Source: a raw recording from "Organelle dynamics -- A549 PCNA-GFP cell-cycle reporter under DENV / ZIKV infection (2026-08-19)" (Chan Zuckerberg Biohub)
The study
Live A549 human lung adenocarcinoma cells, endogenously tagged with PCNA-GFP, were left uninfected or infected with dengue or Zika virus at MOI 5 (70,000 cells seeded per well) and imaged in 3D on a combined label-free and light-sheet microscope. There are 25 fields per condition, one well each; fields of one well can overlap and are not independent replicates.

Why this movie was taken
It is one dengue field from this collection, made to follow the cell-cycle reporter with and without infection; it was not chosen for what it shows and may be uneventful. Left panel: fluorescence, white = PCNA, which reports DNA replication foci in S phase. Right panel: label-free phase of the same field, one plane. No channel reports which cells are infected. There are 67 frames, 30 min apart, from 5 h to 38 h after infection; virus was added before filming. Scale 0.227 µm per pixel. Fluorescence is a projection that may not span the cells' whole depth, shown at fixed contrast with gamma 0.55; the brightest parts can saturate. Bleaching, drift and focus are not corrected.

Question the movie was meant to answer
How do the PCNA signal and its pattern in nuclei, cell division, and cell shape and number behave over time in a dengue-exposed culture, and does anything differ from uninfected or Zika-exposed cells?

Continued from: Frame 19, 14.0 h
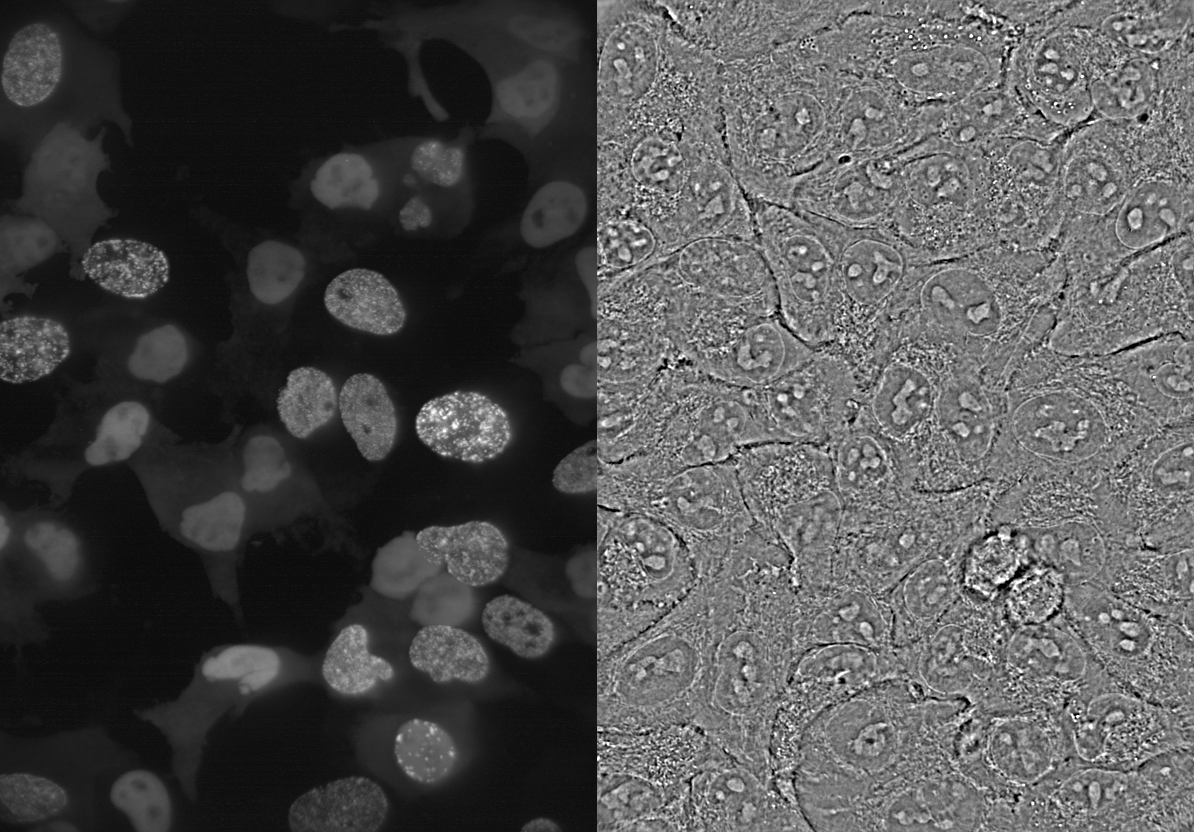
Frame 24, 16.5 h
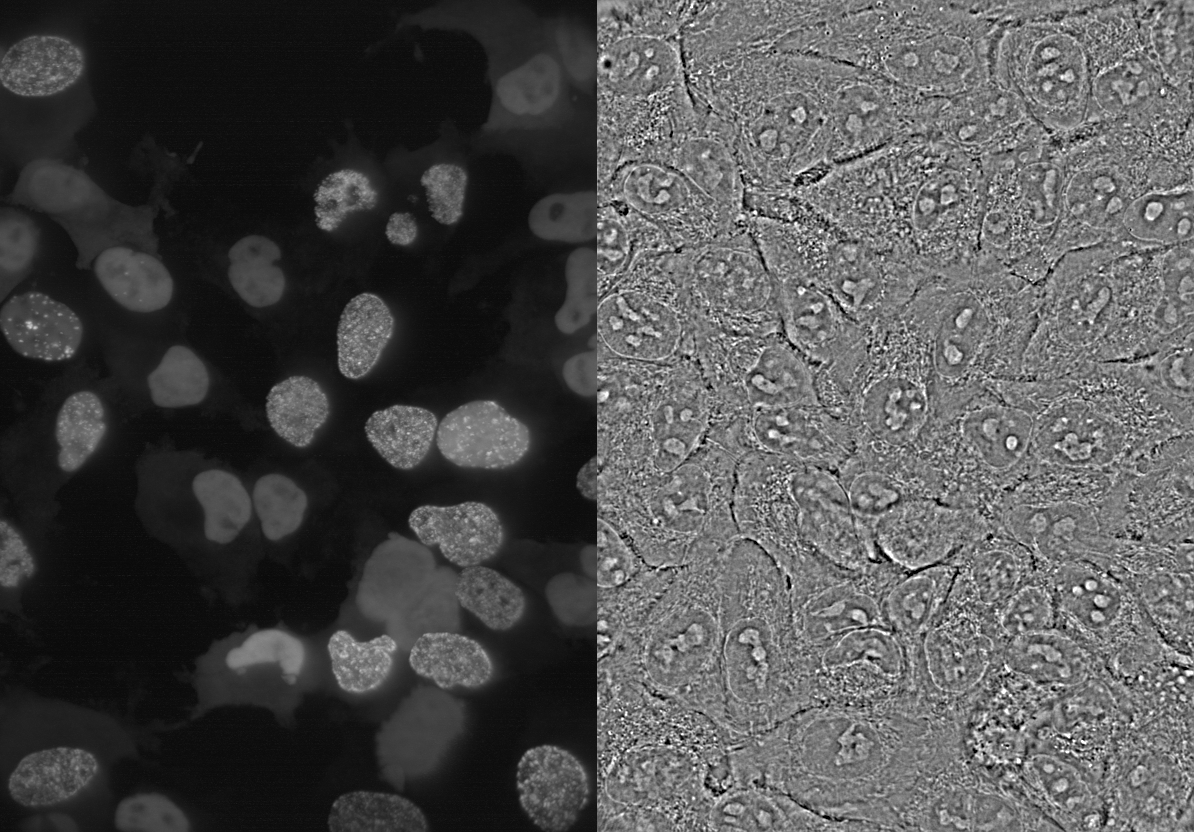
The upper daughter nucleus and its side body replicate in step: PCNA foci persist in both from 14.0 h through 16.5 h, as expected if they share one supply of replication factors. The sister nucleus gains foci only at 15.5 h, so it entered S about 1.5 h later.

At the other end of S phase, the two upper-left nuclei gather PCNA into large, bright foci, then lose most of them within a frame, one by 16.0 h and the other by 16.5 h. The bright right-central nucleus also becomes smoother. Two smooth nuclei on the left gain foci, one at 14.5 h, the other around 15.5 h.

The lowest late-S cell shows how short G2 can be: its last dots vanish by 14.5 h, it is round with dispersed PCNA at 15.5 h and divided at 16.0 h. An untagged central cell divides too. The 14.0 h daughters look slow: PCNA remains spread through them without clear nuclear concentration 2.5 h after division, though overlap could hide this. No general arrest is apparent.

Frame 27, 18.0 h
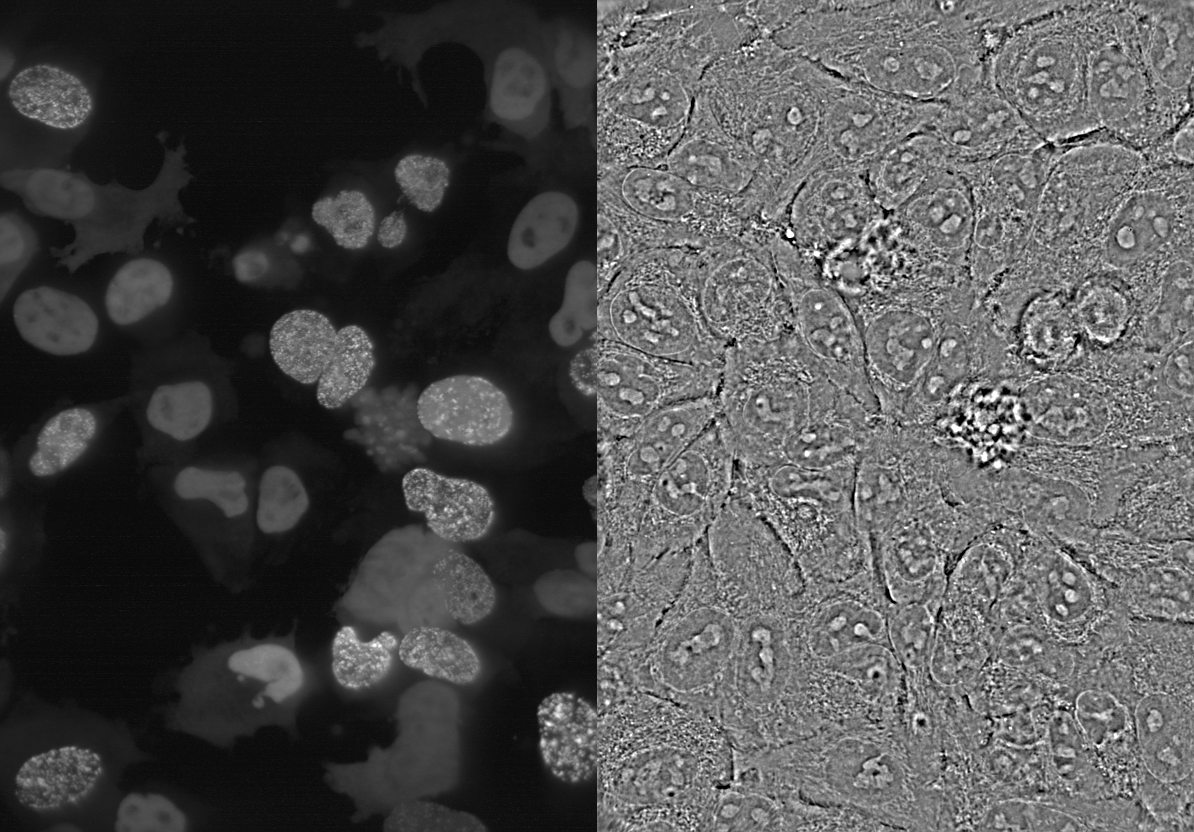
Two tagged cells die over this interval, the first clear deaths in this layer, while their neighbours keep cycling. Beside the bright right-central nucleus, a speckled S-phase nucleus has lost its foci and shrivelled by 17.0 h, and by 17.5 h PCNA lies in a cluster of small blebs. The smooth, lobed nucleus at upper centre breaks down on the same schedule. Both cells contract into knobbly clusters in phase, as expected of apoptosis, in which caspases dismantle the nucleus and actomyosin drives blebbing. Dengue could be responsible, but so could replication stress or background death.

The two upper-left nuclei lose their last dots by 17.0 h, entering G2, and the lower-right nucleus coarsens into late S. The right-central nucleus keeps its foci, so its earlier smoothing was not the end of S. An untagged rounded pair at 18.0 h is probably dividing. The 14.0 h daughters show only faint nuclear outlines after 4 h, with PCNA about as strong in the cytoplasm as in the nucleus. The 16.0 h daughters are also evenly filled after 2 h, so a slow return of PCNA to the nucleus is not confined to one division.

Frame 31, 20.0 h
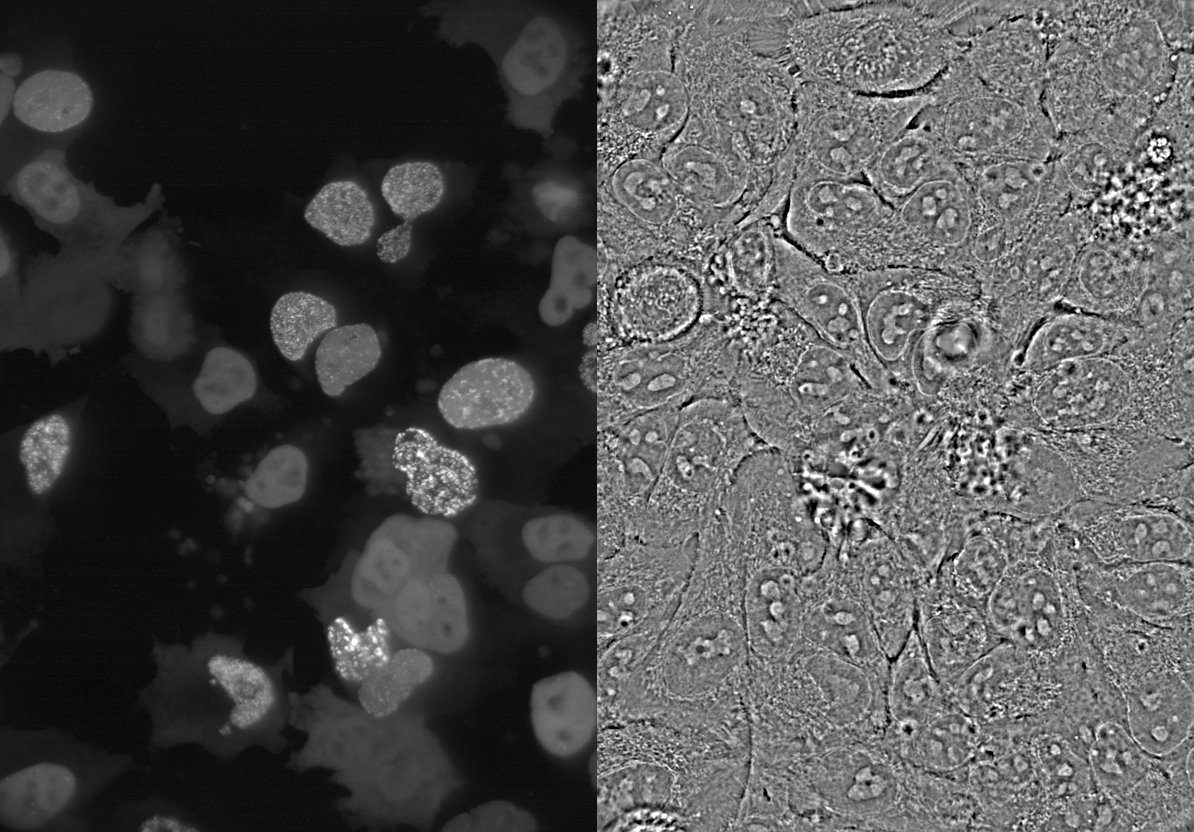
Cell death now continues alongside cycling. Two more tagged cells with smooth, non-replicating nuclei die: one at left-centre contracts at 18.5 h, and one at upper right is a blebbing cluster by 19.0 h. In both, PCNA breaks up or fades and phase shows knobbly fragments, consistent with apoptosis. Adjoining cells survive, so death is scattered. Its timing could fit dengue stress, but without an infection marker that is a guess.

Meanwhile, at least six nuclei lose most replication foci between 18.5 and 19.5 h, finishing S, while the curved nucleus gains them by 18.5 h, entering S. Two left-side nuclei, probably the pair that reached G2 by 17.0 h, enter mitosis about 1.5 h apart. The first appears as two bodies by 20.0 h, and the second has just dispersed its PCNA. The untagged pair respreads, supporting division.

The slow daughters now recover. Both cells of the 14.0 h division have distinct nuclei by 20.0 h, some 5-6 h after dividing, and the 16.0 h pair shows nuclear outlines from about 19.0 h, with PCNA still high in the cytoplasm. This is delayed rather than failed return. A narrow neck from 18.5 h joins the upper side body to its nucleus, so it is probably a nuclear lobe.

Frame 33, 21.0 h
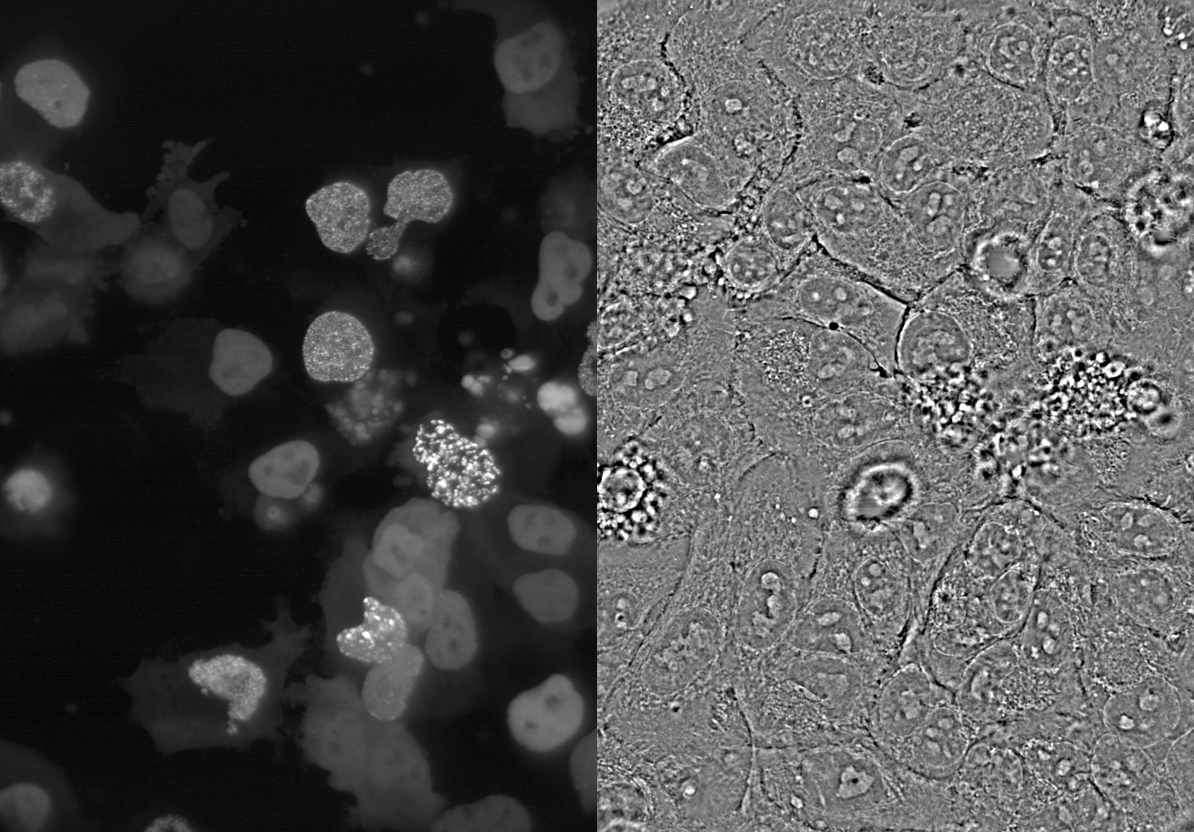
Death is accelerating: three more tagged cells die within an hour, this time from within or near the end of S phase. The bright right-central nucleus and an elongated neighbour, both with sparse residual foci, have shrunk and lost that pattern by 20.5 h, and by 21.0 h both have broken into PCNA-containing bodies. A coarse-focused nucleus at far left, still intact at 20.5 h, is then a small compact ball in a blebbing cell. This speed and shape fit apoptosis, with PCNA dispersing as chromatin collapses. Viral stress is plausible but untested here.

Survivors keep cycling. A smooth left-side nucleus gains foci by 20.5 h, entering S, while the notched lower-central nucleus keeps fewer, larger foci, as expected of late S. The earlier left-side mitotic pair respreads with two faint nuclei, and an untagged cell at the top divides and flattens.

The upper side body stays joined to its nucleus by a narrow neck, and both remain speckled, as expected of one lobed nucleus replicating as a unit.

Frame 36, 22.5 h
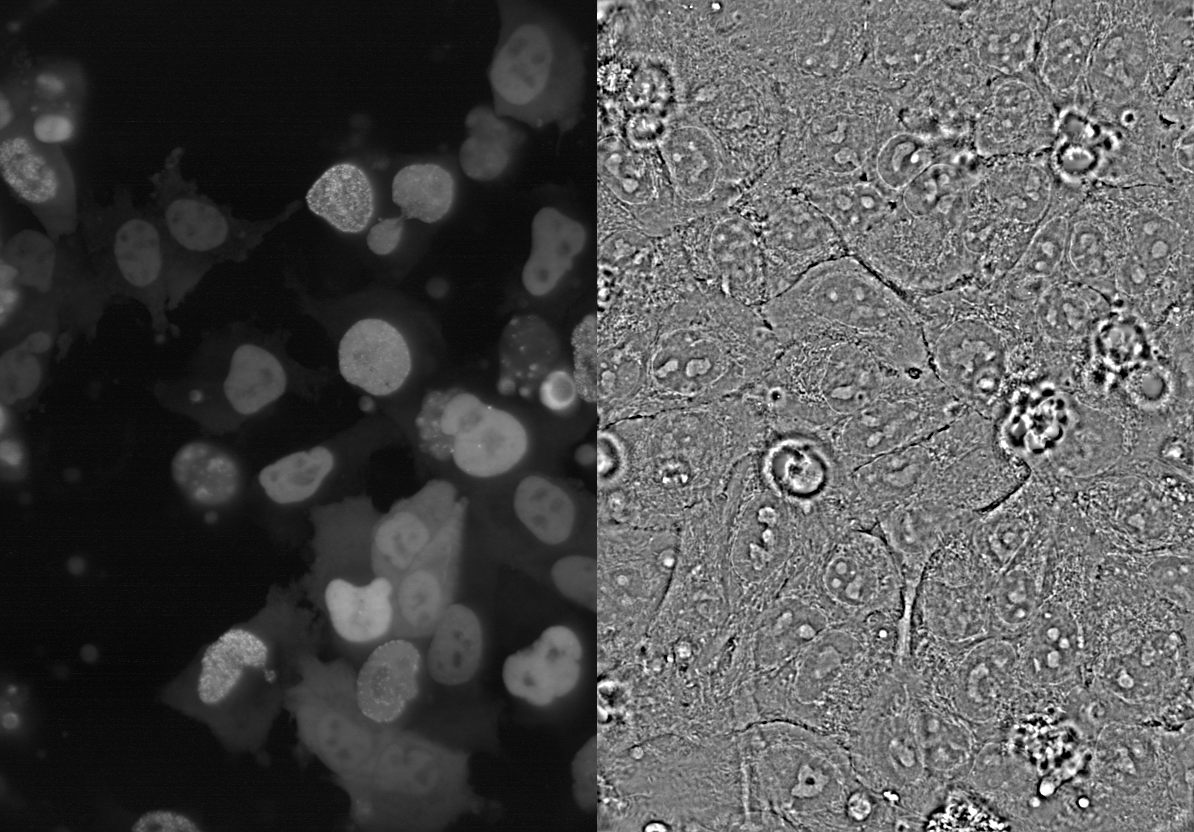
Several cells complete replication together while death keeps pruning the layer. The lobed right-hand nucleus and the notched lower-central one both hold coarse late-S foci at 21.5 h. By 22.0 h the first keeps only scattered dots and the second is smooth, as expected when the last forks terminate and clamps unload. Without its foci, the right-hand nucleus looks bilobed or like two overlapping nuclei that finished together.

Of the upper sisters, the one with the side lobe, first into S at 14.0 h, loses its speckle between 21.5 and 22.0 h, lobe included, while its later sister beside it still replicates in sharp focus. That gives about 8 h of visible replication. No coarse stage preceded the loss, so replication may have been abandoned rather than completed. The central round nucleus also loses about half its speckle contrast by 22.5 h.

A smooth-nucleated cell at upper left collapses by 21.5 h and fragments, fitting apoptosis; two apparently untagged, knobbly cells at the lower edge are probably dying. Yet the left-side daughters have clear nuclei, and an untagged pair at lower left probably divides. Viral stress remains unproven.

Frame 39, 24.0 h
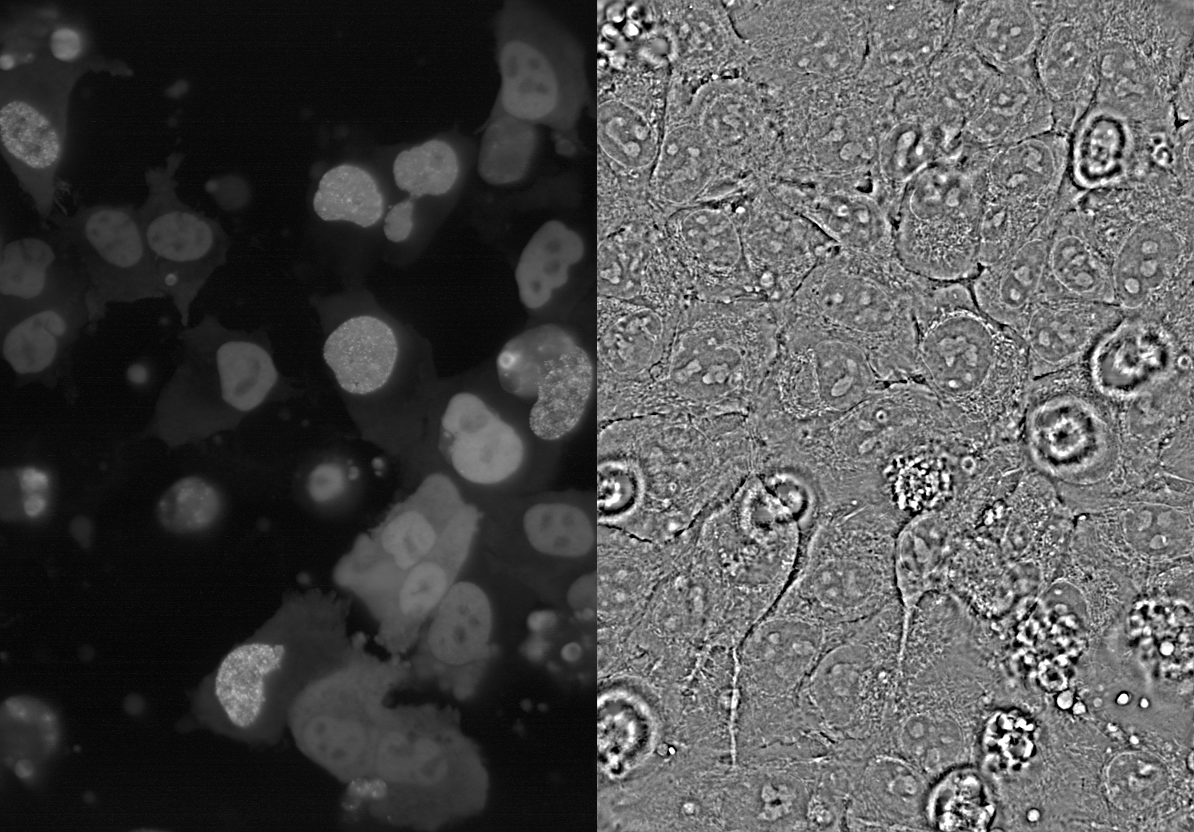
Death and division now run side by side, with three more tagged cells collapsing and one entering mitosis. The lower-right lobed, smooth nucleus shrinks by 23.0 h and is in pieces by 23.5 h. The lower-central nucleus with sparse foci still holds them at 23.0 h, becomes a compact body by 23.5 h and has broken down by 24.0 h. The elongated central nucleus turns angular as its cell becomes granular at 23.5 h, then condenses into a ball. The blebbing, knobbly remains favour apoptosis from several cycle states, so replication stress alone is a less likely cause; dengue remains possible.

The notched nucleus, smooth since 22.0 h, has released PCNA through a rounding cell by 23.5 h, implying a G2 of roughly 1.5 h. It becomes angular by 24.0 h without resolved daughters.

The lobed upper sister stays smooth, so the loss of foci at 22.0 h was lasting. Its neighbour also softens at 24.0 h, possibly from focus. The central round nucleus regains weak speckle at 24.0 h, so some clamps remain on its DNA and it has not cleanly left S.

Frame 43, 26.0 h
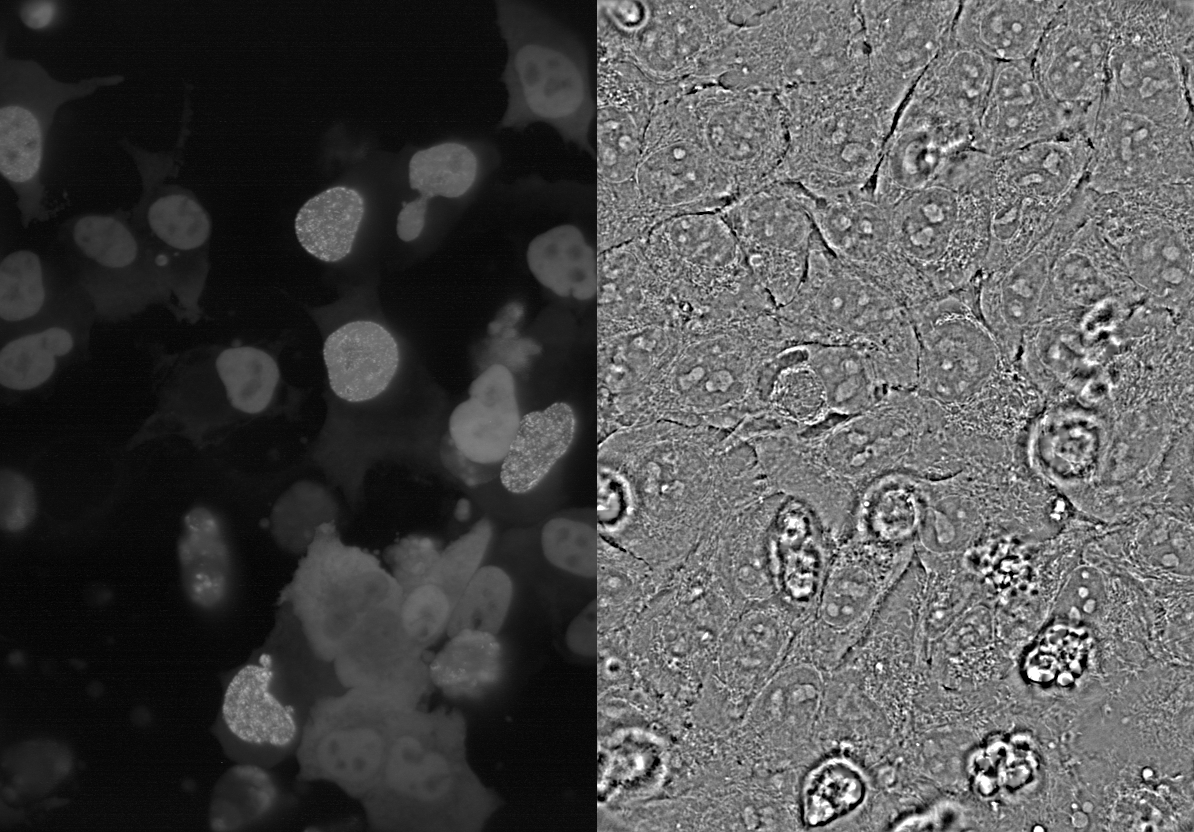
Apoptotic loss continues, and earlier victims now progress to late breakdown. In the central cluster, the upper of two smooth, PCNA-bright nuclei, both daughters of the slow 14.0 h division, is intact at 25.0 h although its cell is already blebbing; by 25.5 h it has fragmented, while its sister survives. The cell that condensed to a ball at 24.0 h fragments, then becomes a smooth, dim sphere by 25.5 h, probably secondary necrosis. At left-centre an untagged cell pulls in its long process around an older PCNA-dotted remnant, which then appears as a larger oval. Engulfment or a second death could explain this; the dots predate it. In the left-central smooth-nucleated cell, clear pockets that exclude PCNA open in the cytoplasm by 26.0 h.

The angular mitotic cell respreads by 25.0 h around two rounded, PCNA-poor areas. These are probably nuclei that have not reimported PCNA, so exit looks slow or incomplete, though overlap could mislead.

The unlobed upper sister again shows sharp foci at 25.0-25.5 h, so its S has lasted about 10 h, while the lobed sister stays smooth. The bilobed nucleus remains smooth about 4 h after losing its foci; uninfected cells here take roughly 3-8 h in G2, so this is no sign of stress.

